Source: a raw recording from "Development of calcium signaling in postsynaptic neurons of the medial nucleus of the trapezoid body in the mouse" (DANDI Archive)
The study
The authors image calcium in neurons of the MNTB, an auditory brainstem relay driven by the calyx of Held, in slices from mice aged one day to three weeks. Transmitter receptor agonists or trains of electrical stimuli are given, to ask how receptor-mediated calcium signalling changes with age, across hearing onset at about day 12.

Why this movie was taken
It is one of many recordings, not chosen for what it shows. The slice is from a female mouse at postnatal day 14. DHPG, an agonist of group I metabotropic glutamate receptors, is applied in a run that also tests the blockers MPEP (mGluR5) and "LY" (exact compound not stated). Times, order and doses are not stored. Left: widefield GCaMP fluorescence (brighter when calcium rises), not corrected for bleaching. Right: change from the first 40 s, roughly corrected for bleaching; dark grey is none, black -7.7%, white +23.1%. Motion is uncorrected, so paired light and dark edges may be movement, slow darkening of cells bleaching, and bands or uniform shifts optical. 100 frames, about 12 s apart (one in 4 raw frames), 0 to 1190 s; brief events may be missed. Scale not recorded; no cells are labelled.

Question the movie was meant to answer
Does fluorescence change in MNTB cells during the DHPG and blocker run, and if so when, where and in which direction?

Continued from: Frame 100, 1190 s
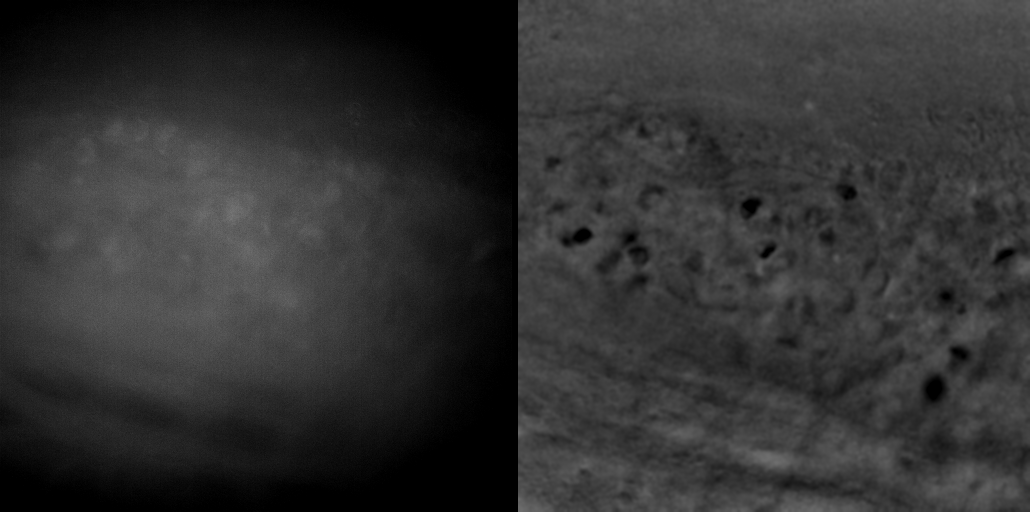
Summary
MNTB principal neurons normally raise calcium when the calyx of Held makes them spike. DHPG bypasses the calyx and activates group I mGluRs, which in other neurons release calcium from stores through Gq and IP3 and often promote calcium entry.

Here the somata began as rings or solidly bright cells (0 s) and none showed a whole-cell rise. From about 84 s the brightest somata darkened relative to nearby tissue, and most kept losing contrast until about 700 s; the soma near the tract fell from 11% above its surroundings to under 2%. Meanwhile some somata along the nucleus edge sharpened, so the slice drifted in depth, and much of the darkening is defocus added to GCaMP bleaching.

The tissue as a whole brightened twice before any correction: by about 3% from 108–132 s to about 216 s, and by about 1% in a step at 733–745 s. The fall steepened from about 914 s, leaving the nucleus about 22% below its start at 1190 s. The margins also flipped between two levels throughout, which is optical.

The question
The movie answers this only partly. Somata change mainly downward and slowly, from about 84 s, and this probably reflects focus and bleaching. No soma shows a convincing DHPG-type rise; the same comparison of soma with surroundings does detect cells brightening in another P14 slice given DHPG alone.

The tissue-wide rises near 2 and 12 minutes recur at similar times in two sister runs, as does a fall at 914 s, so they probably follow solution changes and may mark DHPG arriving, then a second exchange. They involve cell-poor margin and tract without favouring somata, and in the sister runs several switch within one sample, so an optical effect is likelier than calcium; a diffuse neuropil or glial response is not excluded. Without drug times, absence of a somatic response cannot separate MPEP or "LY" block, weak mGluR coupling at P14 and failed delivery, so the blockers' effects cannot be judged. Brief or weak responses could be missed.

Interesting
1. The solidly bright somata lose the most signal, but only because they started with most: brighter and dimmer cells keep a similar fraction, about a quarter, of their initial contrast. That favours a shared cause, defocus and bleaching, over calcium falling in a special group. They may still be stressed: in neonatal cortical slices, GCaMP-filled neurons were calcium-overloaded and did not join evoked activity (PMC11232372). Viability dye, z-stacks and a calcium-insensitive reference fluorophore would help.

2. Not all somata darken on the same schedule. The one near the cell-poor edge and one at the lateral limit of the view fade mostly after about 400 s and are still fading at 1190 s, when the tract-side soma has long levelled off. Late calcium loss or a drug effect is possible, but a tilted slice drifting through focus would do this; moderate confidence. Motion-corrected z-stacks and drug-free runs would test it.

3. A pale diffuse patch among tract-side somata grows slowly until about 750 s and then persists. It was a dim gap, about 5% darker than its surroundings, and ends about 1% darker. Haze filling the gap is likelier than a dendritic, axonal or glial signal; confidence in a biological origin is low. Two-photon imaging with timed DHPG, with and without blockers, could decide.

